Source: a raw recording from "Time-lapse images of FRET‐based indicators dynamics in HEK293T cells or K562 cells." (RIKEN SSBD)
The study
The authors test FRET indicators of binding between cells by clustered protocadherins, adhesion proteins involved in neuronal self-recognition. The collection compares original with optimized linkers, and matched with mismatched protocadherin pairs.

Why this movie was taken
It is one of several recordings of the matched γB2 pair with original linkers. Two separately transfected human HEK293T populations were co-cultured and imaged live 24 h later: one expresses mouse γB2 with the donor mTurquoise2 in EC1, the other γB2 with the acceptor Venus in EC5; both lack the intracellular domain. Confocal, 60x, one plane, close-up of one cell-cell contact. Both panels show the same 27.6 x 7.2 µm field: top, cyan, donor (405 nm excitation); bottom, yellow, acceptor excited directly at 515 nm, not a FRET channel. 60 frames, about 1.08 s apart, 0 to 63.8 s. Between frames 10 (10.0 s) and 11 (11.2 s), a brief full-power 515 nm pulse was aimed at an undrawn 2.8 µm circle, about 80% from the left and 48% from the top of each panel. Lightly smoothed, enlarged 3x (0.046 µm per pixel), fixed contrast per channel, no drift or fading correction; brightest acceptor pixels saturate. No printed clock or scale bar.

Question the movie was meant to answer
How do donor and acceptor signals at the contact behave, inside and outside the targeted circle, before and after the pulse, and is there evidence of FRET between the two cells?

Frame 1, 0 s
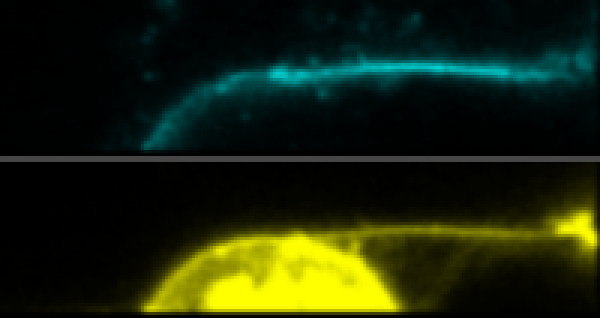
Two HEK293T cells meet here, each displaying mouse γB2 protocadherin without its intracellular domain. From other work, matched clustered protocadherins bind in trans as antiparallel dimers, EC1 to EC4 of one molecule against EC4 to EC1 of its partner. That should bring mTurquoise2 in one cell's EC1 near Venus in the other cell's EC5, perhaps close enough for excited donor to pass energy to the acceptor. The pulse will destroy Venus locally: if FRET is quenching the donor, mTurquoise2 should brighten there as Venus dims.

For now the contact is intact and unbleached. Donor γB2 is concentrated in a nearly continuous line along the junction, with only faint puncta, probably trafficking vesicles, inside the donor cell above. That enrichment fits trapping by trans binding. Acceptor γB2 follows the same line, so both partners are present, though optical overlap cannot prove binding at nanometre range. The saturated acceptor mass below the left part of the contact is probably γB2 in ER and secretory compartments, and much of it cannot be in trans pairs. The target lies on the thin, moderately bright right-hand stretch, just short of the bright acceptor patch at the edge. This frame sets the baseline; it cannot show FRET.

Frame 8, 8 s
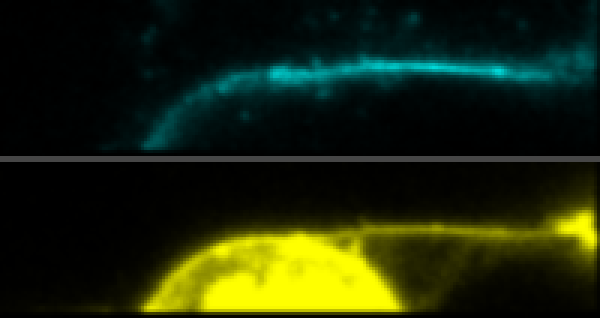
The junction holds steady in the last seconds before the pulse. Donor γB2 keeps the same line and the same brighter stretches, with its total along the target wavering by only 1 to 2%. Venus-tagged γB2 does not fade; it grows about 10 to 15% brighter since the start, along the contact and inside the acceptor cell alike. Routine scanning is therefore not bleaching the contact appreciably, so an abrupt change after the pulse would stand out. The stable donor pattern fits γB2 held in trans complexes, but individual molecules could still exchange without altering it.

The interior is livelier. Small donor puncta above the junction shift or fade between frames, as trafficking vesicles moving through one optical plane would. In the acceptor cell, darker gaps within the bright γB2-filled mass partly fill in. Because Venus brightens across the whole cell at the same time, the cell is probably settling into the optical plane, or Venus itself is brightening, and local membrane rearrangement need not be the cause. At the target's right margin, donor γB2 looks slightly more beaded by 8 s, a change close to frame-to-frame flicker. That sets a caution: a donor change in one bead would not by itself show FRET.

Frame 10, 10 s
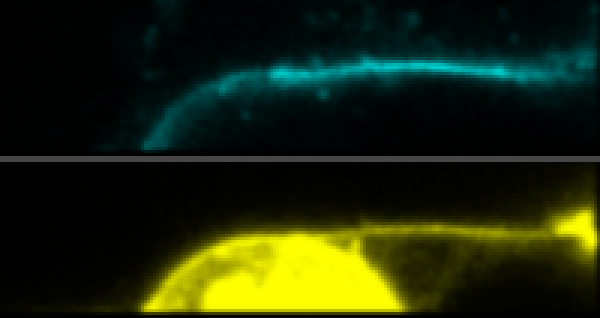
The acceptor cell enters the last pre-pulse frame with its Venus-tagged γB2 still brightening, now about 20% above the first frame along the target, while donor γB2 on the same line is unchanged to within 1 to 2%. A rise shared by the contact and the cell interior is more likely a small movement of the acceptor cell through the plane, or a change in Venus brightness, than γB2 arriving at the junction. The donor shows no matching dip, so this rise gives no sign of extra energy transfer. This frame is the reference for the first one after the pulse. The donor bead noted near the target's right margin at 8 s is slightly less distinct now, which supports reading it as flicker rather than new γB2 clustering. Any donor gain after the pulse should exceed such fluctuations and match the area of Venus loss.

The darker gaps in the γB2-rich mass keep shrinking, in step with that general brightening. A few donor puncta also lie just on the acceptor side of the contact. They could be donor-cell protrusions, γB2 taken up by the partner, or autofluorescent vesicles; these frames cannot distinguish them.

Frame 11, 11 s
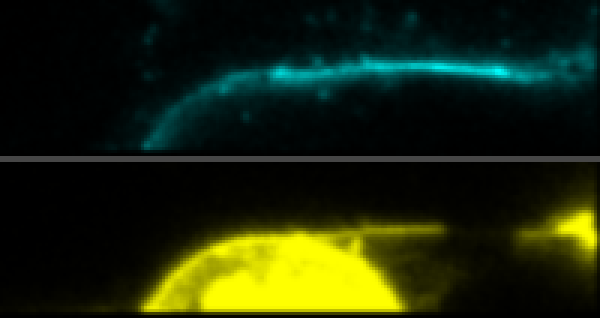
The pulse has destroyed Venus fluorescence along a short stretch of junction while leaving the contact itself intact. Venus-tagged γB2 drops by nearly 90% over about 3.4 µm, slightly more than the targeted circle, and the acceptor-cell haze just beneath loses about four fifths of its signal. The donor line runs unbroken through the gap, so this is bleached Venus, not γB2 leaving or cells separating. The sharp edges, with Venus preserved on both flanks, show that little γB2 exchanged across them before this frame, as expected if trans binding slows diffusion.

Within the same stretch, donor γB2 jumps by about 18% in this one frame, while donor γB2 farther left along the contact changes by only a percent or so. The gain is more than ten times the pre-pulse scatter and spans the whole target, so the bead at its right end does not account for it. That is the direction expected if mTurquoise2 had been losing energy to Venus across the contact, and would correspond to an apparent efficiency near 15%. A bleached-Venus product detected as donor could contribute, although donor signal barely rises in the bleached haze where the contact's own light does not reach. Direct brightening of the donor by the pulse is another possibility: in other work, 500 to 514 nm light raised CFP by 10 to 15% without any YFP present (PMC3072413).

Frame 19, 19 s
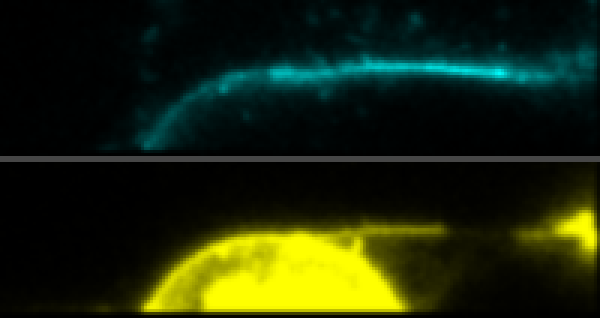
The contact keeps its bleached patch for the next eight seconds, so γB2 along this junction is barely exchanging. The bleached line gains no Venus above the haze behind it, and both flanks end almost where they did at 11 s. A freely diffusing membrane protein (roughly 0.1 µm²/s in other cells) would blur such edges by a micron or more in that time. Trapping in trans-bound γB2 assemblies probably explains the difference, though these frames do not show binding itself. The acceptor-cell haze just beneath behaves differently: it nearly doubles from its bleached level, to about a third of what it was before the pulse, which suggests a looser internal γB2 pool mixing.

Donor γB2 in the target holds its gain of about 17 to 20%, including its right end, so the rise is not a one-frame flicker. The long donor stretch just left of the target stays at its pre-pulse level, so neither donor bleaching nor focus drift is at work there; only a compact cluster farther left is a few percent dimmer. Persistence beside missing Venus strengthens the FRET reading, but a lasting bleached-Venus product or a donor brightened by the pulse remains possible.

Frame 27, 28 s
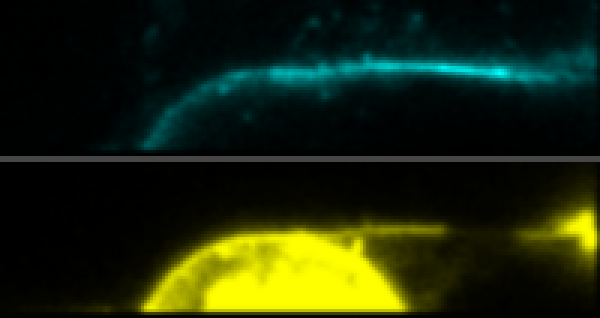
Seventeen seconds after the pulse, the junction still holds its bleached gap, so unbleached Venus-tagged γB2 is not measurably replacing bleached molecules. Both gap edges stay essentially in place, and the slight glow now across the gap belongs to the recovering acceptor-cell haze, not to a refilled line. That extends the case for immobile, probably trans-bound γB2, although the cell's supply by secretion may simply be slower than this.

Donor γB2 keeps its gain in the target at nearly 20%, and its brightest stretch still drops off near the gap's right margin. The match in position and the absence of decay fit mTurquoise2 staying unquenched while its acceptor partners remain dark. A stable bleached-Venus product or lasting photoactivation of the donor would behave the same way, so longer persistence no longer separates these explanations.

In the acceptor cell, gaps in the γB2-rich mass become visible again as its brightest parts dim slightly below detector saturation. Membrane compartments may also be rearranging, but saturation hides too much to tell.

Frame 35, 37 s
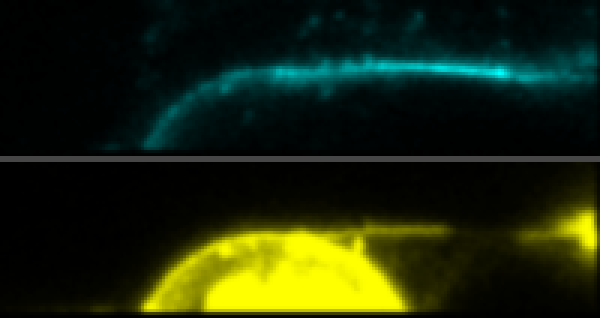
The target changes little over these nine seconds, so 26 s after the pulse the acceptor cell still has not measurably replaced its bleached γB2. The bleached line stays dark and both edges hold within about 0.15 µm, while the left flank looks only slightly dimmer, more like mild scan bleaching than loss of γB2 into the gap. Beyond the gap on the other side, the bright acceptor patch begins to shrink and retreat from the target, probably a γB2-rich fold or protrusion moving out of the plane, and the Venus line leading to it is down by nearly a fifth from its pre-pulse level.

Donor γB2 remains bright through the gap, with its bead still at the right margin. Just beyond that margin the donor line has crept up nearly 10% while Venus there fell. Slight unquenching could do this, but so could membrane shifting into the plane, and the slow change is unlike the step inside the target. This record speaks mainly to the acceptor side: donor γB2 could exchange without leaving a mark, because newcomers facing dark Venus would be unquenched too. A lasting donor gain therefore fits FRET lost with immobile acceptors, but says little about donor mobility and still does not exclude a bleached-Venus product.

Away from the contact, donor puncta keep shifting inside the donor cell.

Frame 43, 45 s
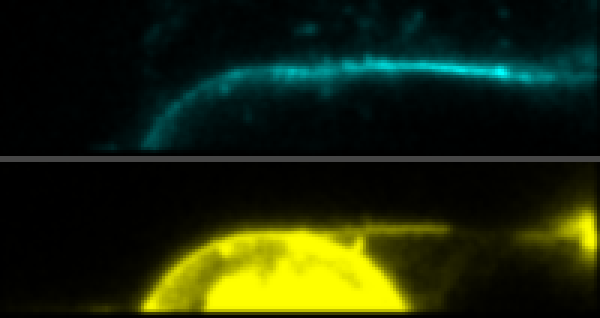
The junction remains locked in place: 34 s after the pulse, the acceptor cell still shows no measurable return of Venus-tagged γB2 to the bleached stretch. The left edge of the gap is nearly as abrupt as before. With less than about 0.4 µm of blurring, effective diffusion there is roughly a few thousandths of a µm²/s or less, far below a free membrane protein. That fits γB2 held in trans-bound assemblies, though crowding or slow membrane supply could contribute.

Donor γB2 stays bright through the gap, still compatible with lost FRET. Just beyond the right margin, the donor line looks a little more beaded by 45 s and is about 10% brighter than before the pulse. Venus survives there but has lost over a fifth of its signal, and the bright acceptor patch beyond keeps shrinking. This stretch is thus no longer a stable control; acceptor loss and membrane movement could both raise its donor.

One donor spur on the acceptor side stays attached to the contact throughout, more like a membrane fold or tethered protrusion than a free vesicle, while puncta inside the donor cell keep shifting.

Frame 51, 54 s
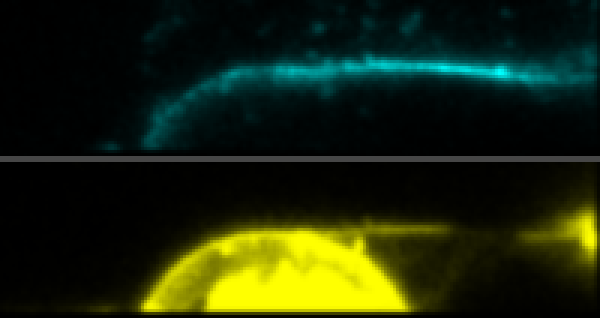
The acceptor cell still has not measurably refilled its bleached membrane 43 s after the pulse. The bleached line stays dark, with its left edge shifted by only about 0.15 µm in all. This keeps supporting slow acceptor exchange, probably through trans-bound assemblies. The left flank has dimmed modestly, more like scan bleaching than γB2 draining into the gap. The right flank has lost about a quarter of its Venus, and the bright acceptor patch beyond it goes on shrinking, so movement of that membrane out of the plane probably adds to bleaching there.

Donor γB2 remains nearly 20% above its pre-pulse level across the target, while the beading beyond its right margin smooths out again, so that was membrane or focus flicker. The bead at the right margin is now the exception, gaining more than the rest of the target; slow local clustering or a membrane fold could add to any lost FRET there. Donor γB2 is also bright just left of the gap, beside intact Venus, so brightness alone partly reflects local γB2 density; only the change from the pre-pulse baseline tests FRET, and that left stretch shows almost none.

Donor puncta shift, and gaps in the acceptor cell's γB2-rich mass become slightly more distinct, through membrane rearrangement, mild fading, or both.

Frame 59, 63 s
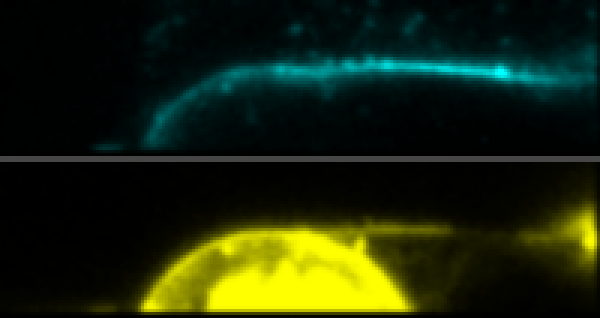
The acceptor cell ends the recording without visibly refilling its junction: 52 s after the pulse, the bleached line is still dark. Its left edge has softened only at the foot, by about a quarter of a micron, which implies effective diffusion near 0.001 µm²/s. The right edge slopes into a dim flank, so it constrains mobility less, and the bright acceptor patch beyond has shrunk to a narrow remnant. Stable trans-bound assemblies remain the likeliest reason for the slow exchange, though binding itself is not seen.

Donor γB2 stays bright through the target. The bead at its right margin has grown to about 30% above its pre-pulse level, while the rest of the target holds a gain of 15 to 20%, so a slow local process adds to the original step there. Farther left, beside intact Venus, the line looks briefly more beaded. Donor puncta keep shifting and the γB2-rich compartments change little.

Overall, an abrupt, local, lasting donor gain appeared with Venus loss, well above the scatter and nearly absent from the left flank. That supports FRET between the cells at an apparent efficiency near 15%. It does not prove it: mismatched pairs, a bleached acceptor-only cell and a pulsed donor-only cell would test binding dependence, a bleached-Venus product and donor photoactivation.

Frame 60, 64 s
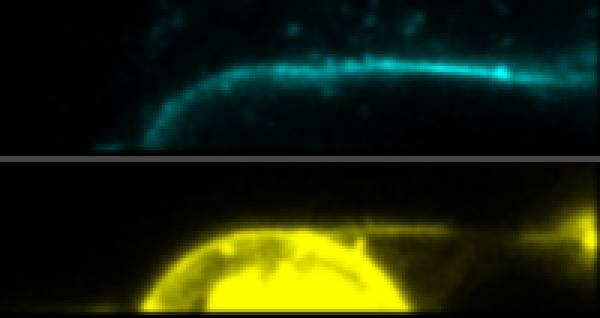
The junction does not visibly change in the last second. Venus-tagged γB2 is still missing from the bleached stretch about 53 s after the pulse, with the left edge of the gap in the same place, so the acceptor cell's γB2 there remains essentially unexchanged.

Donor γB2 stays bright across the target and keeps its bead at the right margin. The beading noted at 63 s farther left, beside intact Venus, is already less distinct, so it was probably flicker rather than γB2 clustering. A faint donor streak on the acceptor side also fades slightly within this single frame, as a small structure leaving the optical plane would.

Such one-second fluctuations move the target's donor total by only a percent or two, far less than its gain of about 18%. The persistence of that gain still favours lost FRET between the cells, without ruling out a bleached-Venus product or a donor brightened by the pulse itself.

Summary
Two HEK293T cells meet along one contact where γB2 from both concentrates, probably because matched ectodomains bind in trans. If they do, donor mTurquoise2 in one cell may lie near enough to Venus in the other to lose energy to it.

From 0 to 10 s, donor γB2 kept a steady line (within 1 to 2%), while Venus brightened about 20% across the acceptor cell, probably through small cell movement or a change in Venus itself. By 11 s the pulse had removed nearly 90% of Venus over about 3.4 µm, and donor γB2 still crossed the gap unbroken, so the contact survived. The donor rose about 18% in that stretch within one frame and kept that gain to 64 s.

Venus did not measurably refill the bleached line over 53 s. The gap's left edge moved only about 0.15 µm at half height and softened slightly at its foot; the acceptor cell's γB2-rich mass shifted the same way, so cell movement or limited spreading may explain it. The acceptor cell's γB2 therefore exchanges slowly at the junction (effective diffusion near 0.001 µm²/s), as expected for trans-bound assemblies.

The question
Largely answered for this contact. Inside the target, Venus falls almost to background between 10 and 11 s and stays low, while the donor steps up by about 18%, an apparent FRET efficiency near 15%. Outside, Venus shows no abrupt loss and later dims beside the gap, most on the right. The left donor flank stays within a few percent of baseline throughout; the right flank creeps up about 10% as its Venus fades and the nearby acceptor patch shrinks. Frames at 10 and 11 s carry the main evidence, and 28, 54 and 64 s show persistence.

An abrupt, local, lasting donor gain where acceptor was lost supports FRET between the cells. It spans the whole target, so the bead at its right margin does not explain it. In the bleached acceptor-cell haze the donor channel barely rises for the Venus lost, which argues against a bleached-Venus product as the main cause, though that pool mixes. Direct donor brightening by the pulse, seen for CFP in other work (PMC3072413), is not excluded. This movie cannot show that binding is required.

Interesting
1. Near the left part of the contact, beside intact Venus, a compact donor γB2 cluster loses about 17% and becomes a beaded stretch between 0 and 64 s, while the bead at the target's right margin grows to about 30% above its baseline. Donor line between them barely fades, so bleaching is unlikely; assemblies may be rearranging or membrane shifting through the plane; moderate confidence in the changes, low in the cause. Bleaching the donor in a small region, with z-stacks, would measure donor mobility directly.

2. Acceptor-cell haze beneath the target loses about four fifths of its signal with the pulse, then returns to nearly half its former level while the junction line stays dark. Internal γB2, perhaps in ER, is probably more mobile than contact γB2; moderate confidence, because the haze may be partly out of focus. An ER marker and matched bleaches of ER, free membrane and contact would test this.

3. The bright acceptor patch beyond the target shrinks steadily from about 20 s to the end, losing roughly two thirds of its brightest area. It may be a fold or protrusion leaving the plane, or bleaching; z-stacks would separate these.

4. Donor puncta and a tethered spur lie on the acceptor side. They could be membrane folds, protrusions or γB2 pulled into the partner; I am confident they are there, but not what they are. Membrane dyes for each cell, an endosome marker and endocytosis block would separate these.

